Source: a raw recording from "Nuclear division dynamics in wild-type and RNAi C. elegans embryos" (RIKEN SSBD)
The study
A collection of 3D time-lapse recordings of early C. elegans embryos, either wild type or with one gene silenced by RNAi, made to measure nuclear division dynamics.

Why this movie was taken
It is one untreated wild-type (N2) embryo of several in the collection; it was not chosen for a particular event and may be uneventful. Imaging is label-free DIC, so there is no fluorescent marker: contrast comes from optical differences within the embryo and gives a shaded, relief-like look that is not true height. The six panels are six focal planes of the same embryo, 3.5 µm apart, in reading order (top left to bottom right), so a nucleus can pass from one panel to the next and one nucleus can appear in adjacent panels. Scale 0.158 µm per pixel. There are 180 frames, 40 s apart, from 0 to 119.3 min; time zero is the start of the recording, and time since fertilisation is not recorded. Anterior is not marked. Each frame was shrunk and divided by its median brightness, so overall brightness changes mean nothing. In this copy 31 frames are missing and black; what happened in them cannot be seen.

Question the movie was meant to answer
When and where do nuclei divide in an untreated early embryo, and how do their number, position and timing change over the recording?

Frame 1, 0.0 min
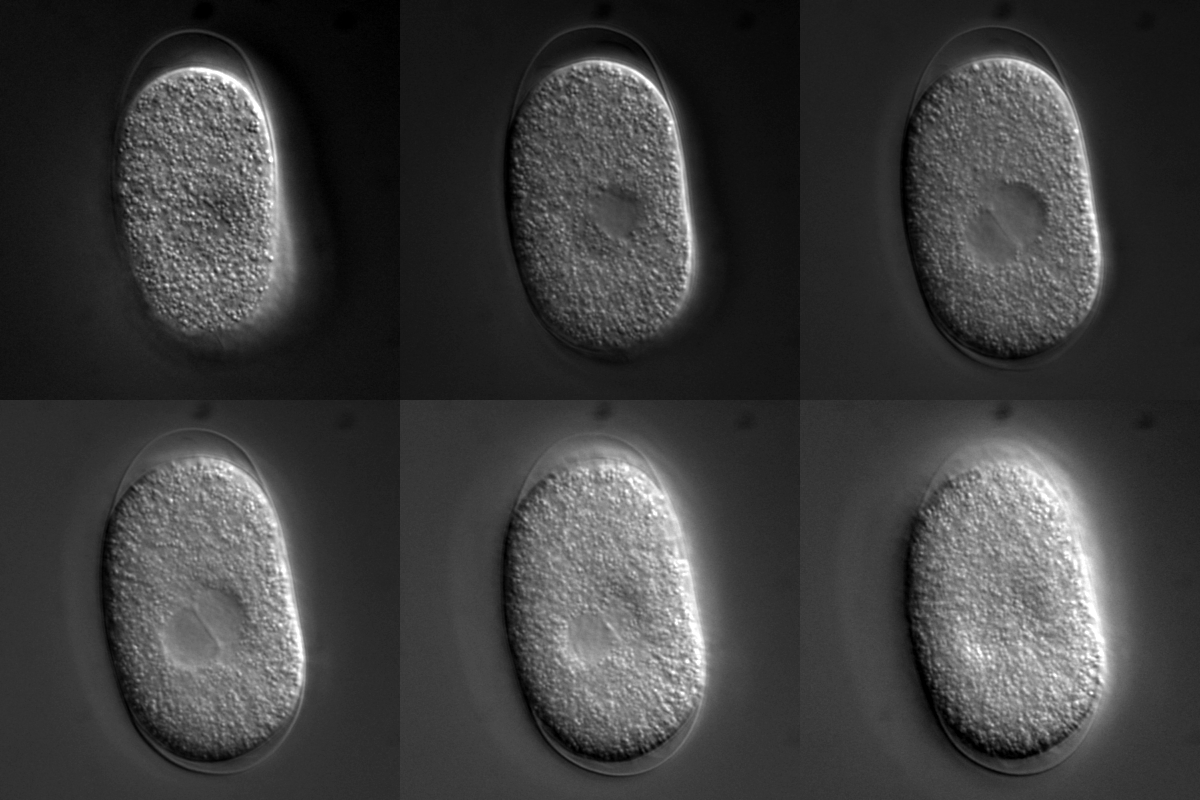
This is a one-cell *C. elegans* zygote inside its eggshell, with the egg and sperm pronuclei now pressed together but not yet merged into a spindle. Yolk and lipid granules roughen the cytoplasm under DIC, while the pronuclei exclude them and appear as two smooth discs separated by a thin oblique line where their envelopes abut. One sits mainly in the second and third planes and its partner in the third to fifth, so the pair is tilted in depth. No furrow divides the cell.

From other work, sperm-derived centrosomes nucleate microtubules that bring the pronuclei together, usually in the posterior half; dynein-dependent pulling then centres the complex and rotates the centrosome axis onto the long axis. The envelopes then break down and the spindle shifts posteriorly, giving a larger AB and a smaller P1 that divide out of step. Here the complex is already near mid-length, so centration is probably well advanced, while the oblique interface suggests that rotation is unfinished. Its slight offset toward the end with the narrower eggshell gap hints that this end is posterior, but only the first division can test that.

With no perturbation, the recording provides the normal timetable and positions of nuclear division.

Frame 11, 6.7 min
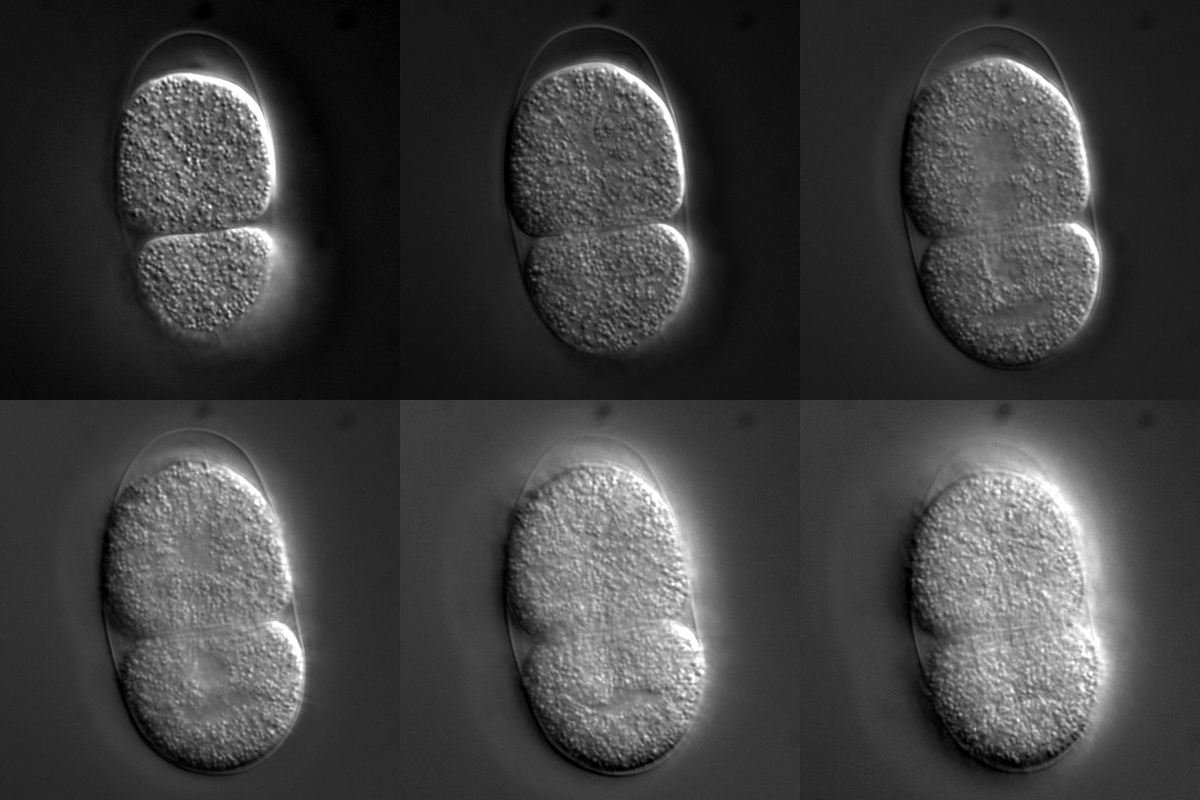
The zygote has completed its first mitosis and is finishing cytokinesis, producing unequal daughters. By 1.3 min the pronuclear pair is smaller, its interface is nearly lost and it lies slightly farther from the narrow-gap end, consistent with late centration and the approach of envelope breakdown. By 3.3 min no pronuclei remain, and a granule-poor zone along the long axis marks the spindle region, so the centrosome axis has probably finished rotating. A furrow then divides the cell before 6.7 min.

The larger cell at the wide-gap end is AB and the smaller is P1, supporting the earlier guess that the narrow-gap end is posterior. From other work, PAR polarity strengthens posterior cortical pulling through GPR-1/2, LIN-5 and dynein, displacing the spindle and therefore the furrow.

Neither daughter has a clearly rounded nucleus yet. P1's curved, granule-free band across its long axis probably marks the posterior centrosome, flattened by cortical pulling in telophase; AB's patches are more diffuse.

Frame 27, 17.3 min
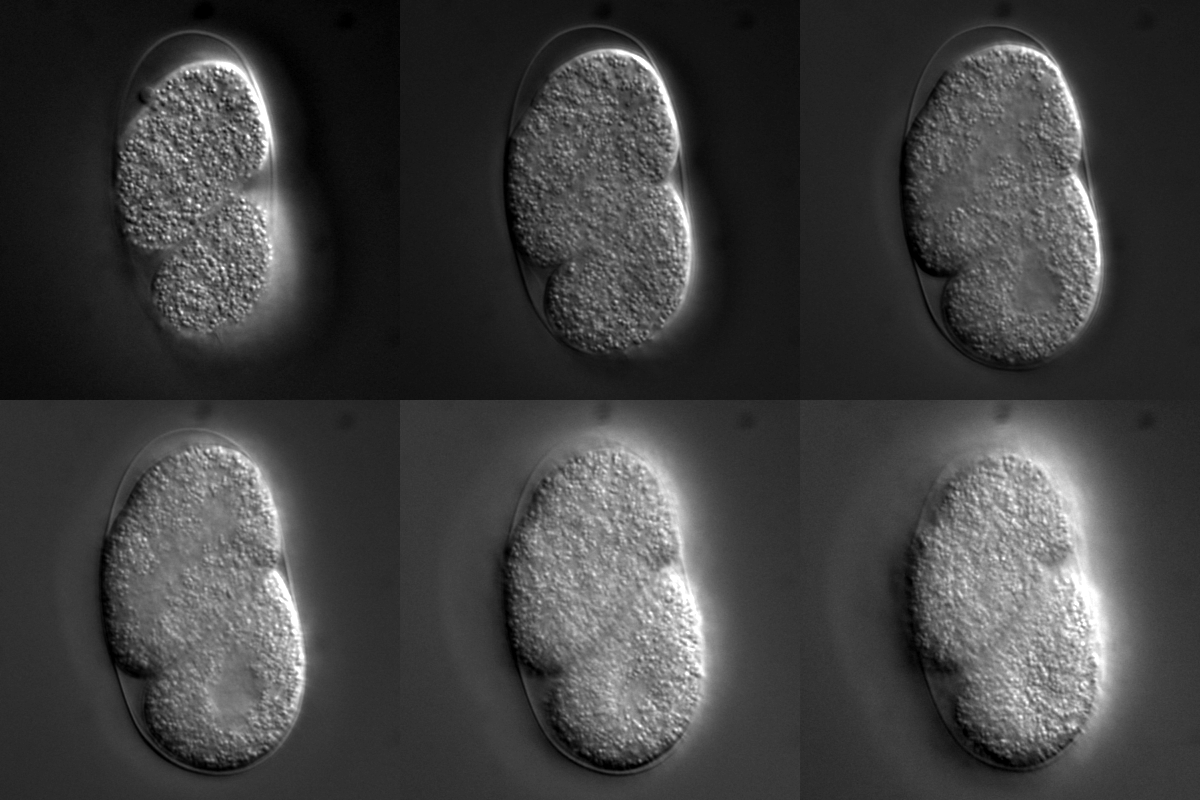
AB has entered mitosis ahead of P1, strengthening the identification of the larger cell as AB and of P1's end as posterior. Both daughters had rebuilt smooth, granule-excluding nuclei by 8.7 min, and these grew into clear discs by 12-14 min, as expected when chromatin decondenses and nuclear import swells the envelope during a short interphase.

Both nuclei remain at 15.3 min, but by 17.3 min AB's is gone. Two granule-poor areas now lie obliquely apart in AB, probably around the spindle poles in anaphase, though no furrow cuts AB yet. P1 keeps one clearing with less distinct edges, so it is probably late in prophase or near envelope breakdown. From other work, AB's lead reflects its larger size and richer supply of PLK-1 and CDC-25.

AB has elongated within the confining shell, tilting its contact with P1 and pushing one flank posteriorly. That flank probably foreshadows ABp and the dorsal side.

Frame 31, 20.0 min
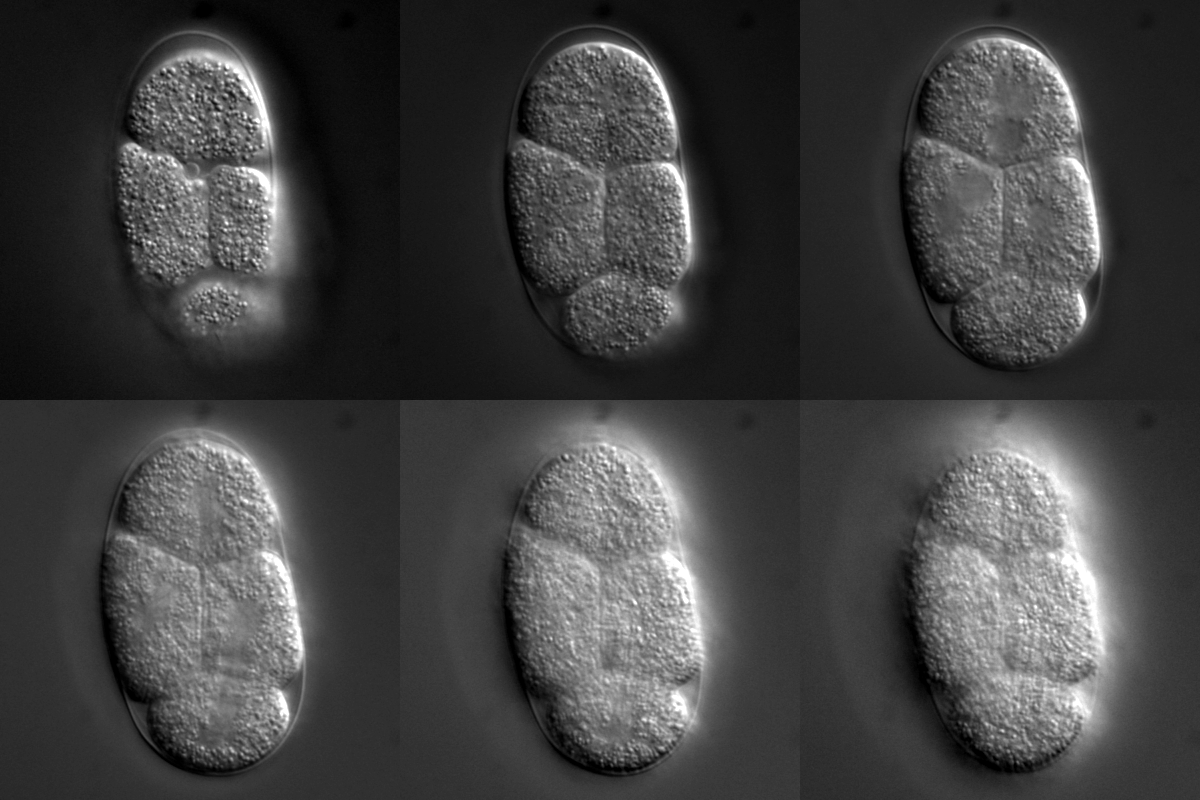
The embryo has reached the four-cell stage, with AB dividing before P1. AB's cleft appears at 18.0 min, deepens at 18.7 and separates ABa from ABp by 19.3. P1's clearing loses its rounded outline and lengthens along the cell, fitting envelope breakdown and spindle elongation; P1 is still undivided at 19.3 but split into larger EMS and smaller P2 at 20.0. That is abrupt for one 40 s step, given AB's slower furrowing, so a recording gap is possible.

Division within the shell and cell-contact forces probably slid ABp posteriorly into the rhombus. ABp now touches P2 but ABa does not, confirming the flank predicted to become dorsal, with EMS opposite and ventral. In other work, P2's APX-1 activates GLP-1/Notch in ABp, while its MOM-2/Wnt polarises EMS.

Small clearings in ABa and ABp probably mark centrosomes and re-forming nuclei; EMS and P2 lack distinct nuclei.

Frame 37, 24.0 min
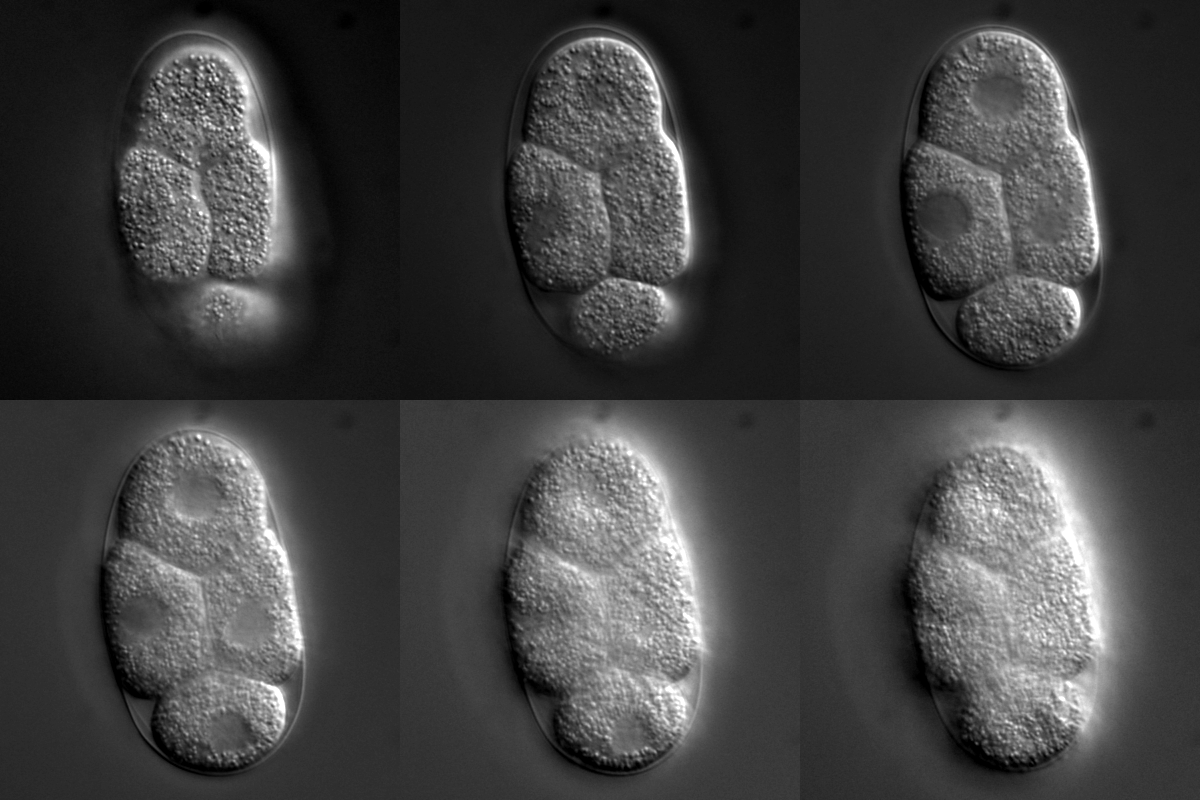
All four cells are now in interphase with rebuilt nuclei, and no cell divides over this interval. Reassembly follows birth order: ABa and ABp have distinct clearings by 20.7 min, close to the boundary they share, while EMS and P2 show rounded nuclei only by 22.0 min, near theirs. Because sister nuclei form beside the new division plane, this pairing independently supports the cell identities.

The nuclei then enlarge, probably as import swells the envelopes and chromatin decondenses, and move away from these birth sites. ABa's shifts anteriorly, ABp's toward mid-cell and deeper in focus, and EMS's anteriorly from P2. Centrosome-linked microtubules and dynein probably centre them. P2's nucleus stays smallest, fitting its smaller cytoplasm and later birth.

The cells also settle against one another: EMS extends anteriorly along ABa, and ABp briefly rounds into EMS before its corners sharpen, probably as cortical tension relaxes and adhesion spreads after cytokinesis. ABp keeps its P2 contact, so Notch signalling could be under way, though DIC cannot show it.

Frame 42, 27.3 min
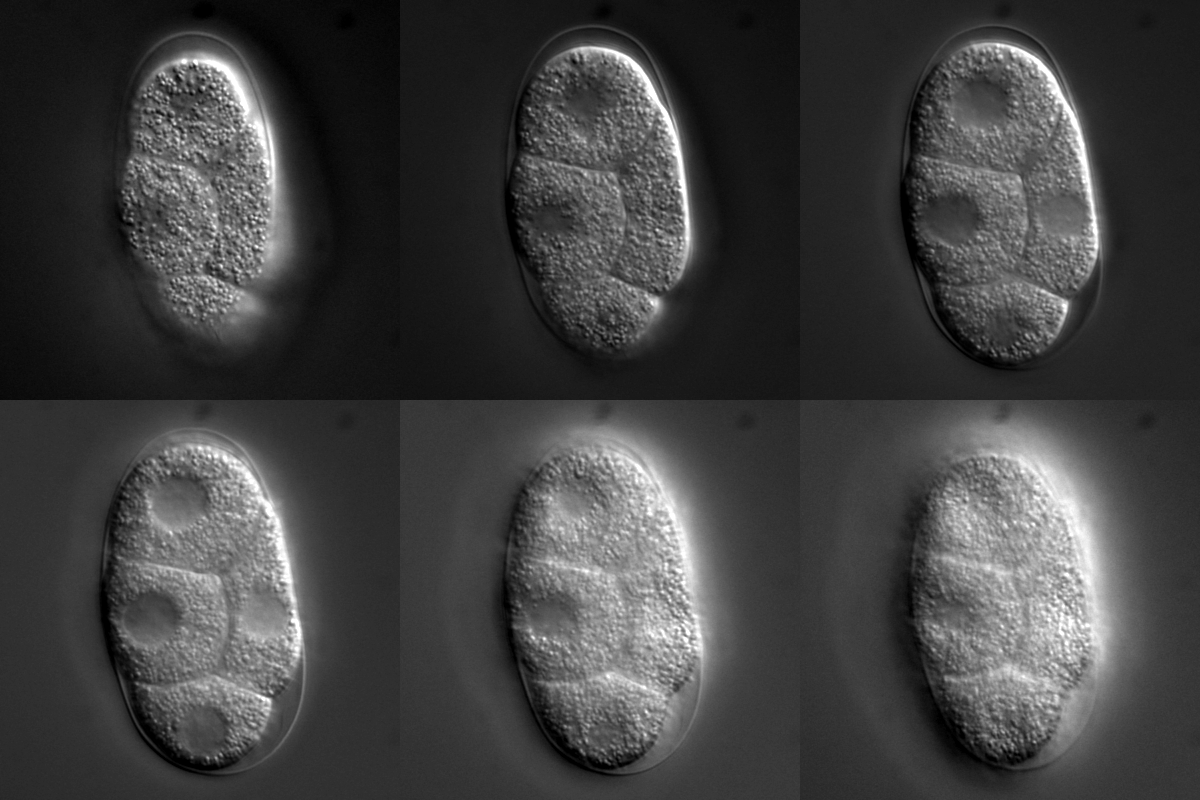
All four cells remain in interphase, or at most early prophase, while their contacts spread and the embryo becomes more compact. ABa, ABp, EMS and P2 each keep one nucleus, with no furrow. P2's nucleus becomes more distinct and now appears in more planes, so it has probably both grown and moved. EMS's nucleus stays near its outer, ventral surface and becomes clearer in the third plane.

EMS pushes a tapering edge anteriorly along ABa, and the ABa-ABp boundary swings from oblique to nearly transverse. Much of this has happened by 26.0 min. The notched outline smooths and ABa withdraws from the anterior eggshell, so the cells are packing against one another. Cadherin adhesion and actomyosin tension, with an actin-driven protrusion in EMS, probably contribute.

P2 shifts toward ABp's flank: the gap there closes and one opens beside EMS. Its narrow contact with ABp broadens while it still touches EMS, giving more membrane for APX-1 and MOM-2 signalling, whose activity remains unseen.

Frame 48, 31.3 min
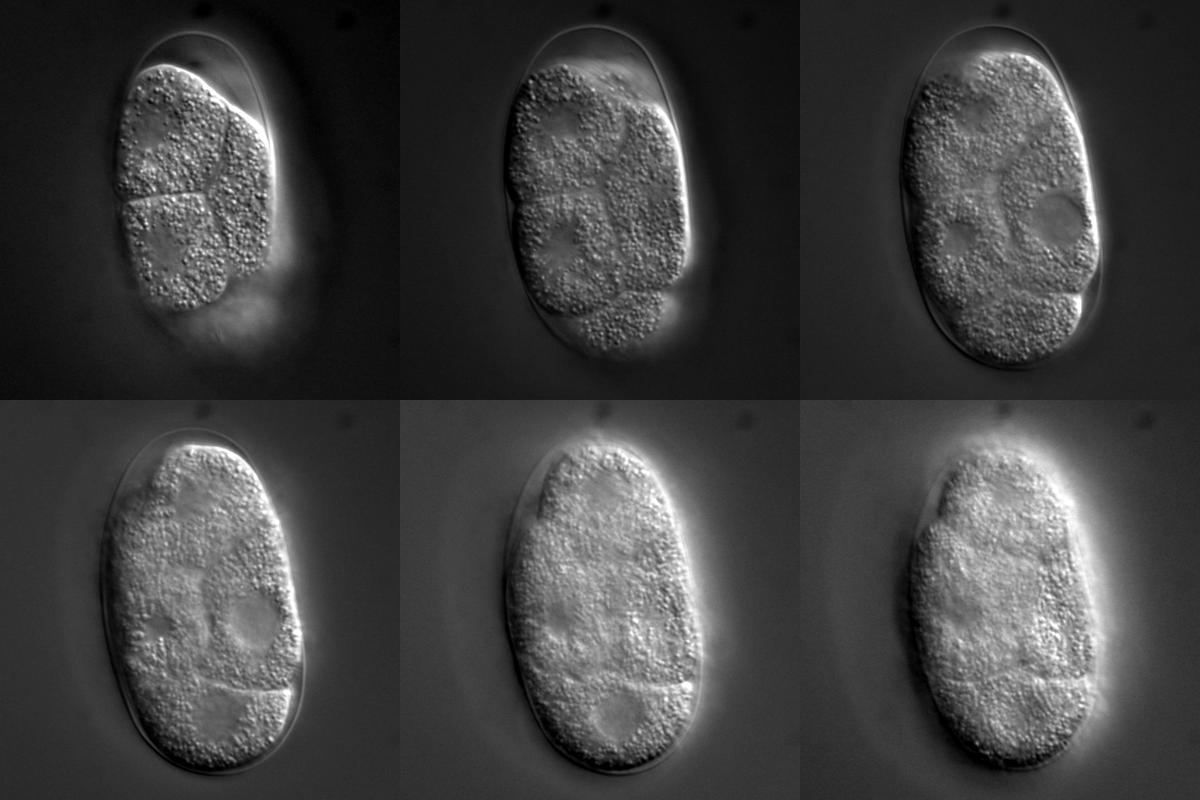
ABa and ABp enter mitosis together, ahead of EMS and P2. Their nuclei shrink and lose their sharp edges from about 28.7 min, and by 30.7 min only smaller clearings remain, fitting envelope breakdown and spindle assembly. At 31.3 min separate clearings lie in shallow and deep planes, so both spindles probably run largely through the depth, along the future left-right axis. The cells are likely in anaphase or starting cytokinesis; completed furrows are not resolved.

The AB cells also begin to skew. By 30.7 min a gap has already opened beneath the shell on the shallow anterior-ventral side, where none lay at 29.3. Movement is fastest between 30.7 and 31.3 min: the shallow halves slide posteriorly and dorsally, ABp's by roughly 2.5 µm, while ABa's deep half pushes ventrally and slightly anteriorly, opening an opposite gap. In other work, chiral counter-rotating actomyosin flows in dividing ABa and ABp drive a skew of about 20° (PMC7394549) and place left daughters anterior, so the deep side is probably left. This would be the first visible left-right asymmetry.

EMS and P2 keep large, clear nuclei, showing the AB lineage's lead persists. P2's nucleus now sits deeper.

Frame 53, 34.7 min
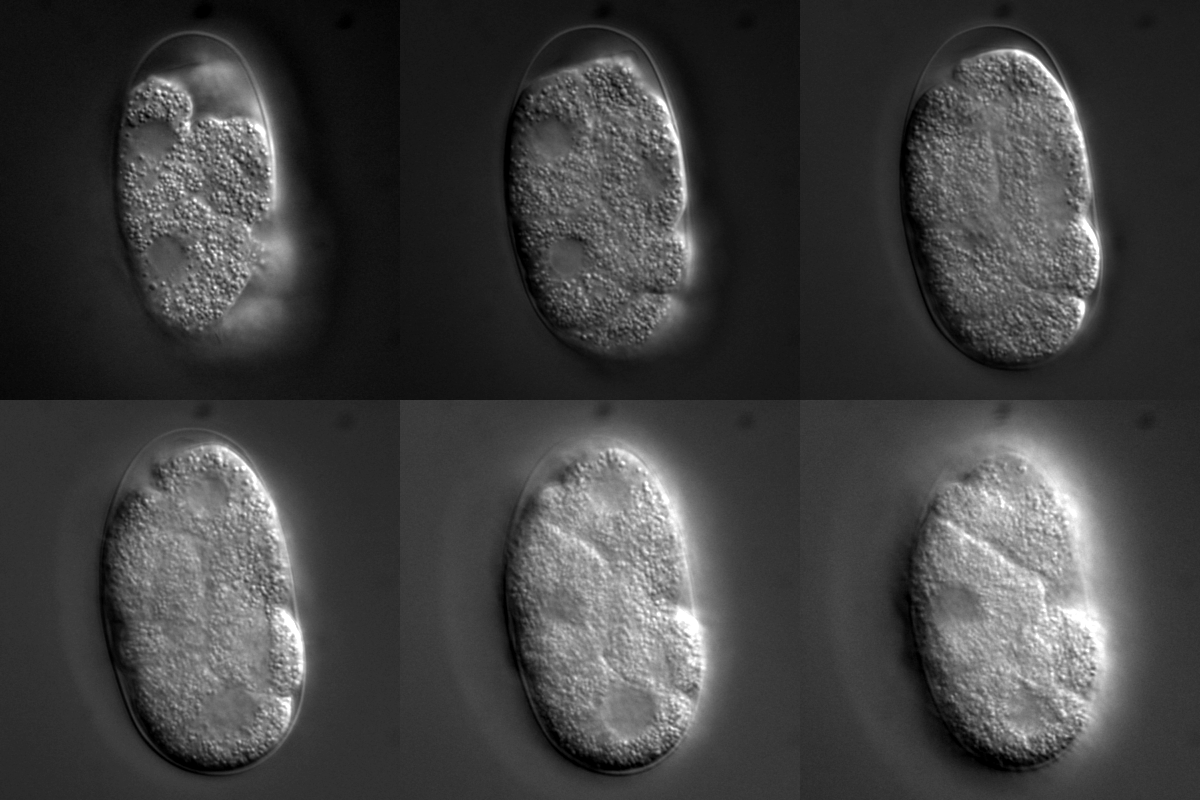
ABa and ABp complete division across the depth of the embryo, and EMS follows into mitosis. Rebuilt, granule-excluding nuclei sharpen in all four AB granddaughters by 33-34.7 min: ABar and ABpr in the shallow planes, ABal and ABpl in the deep ones. These paired depths confirm left-right spindles. ABal stays far anterior while ABpl advances along the dorsal flank, closing much of the gap behind it and meeting ABal along a sharp oblique border, so the skew persists after cytokinesis. This supports the deep side as left.

EMS's nucleus shrinks and fades between 32.0 and 33.3 min and is gone by 34.0, fitting envelope breakdown. At 34.7 min a ventral furrow indents several planes, separating anterior MS from E beside P2, though completion is not resolved. Its position implies an anterior-posterior spindle; in other work, P2's MOM-2/Wnt and MES-1/SRC-1 signals orient it and give E its endoderm fate.

P2 keeps its nucleus, so it is the last to divide.

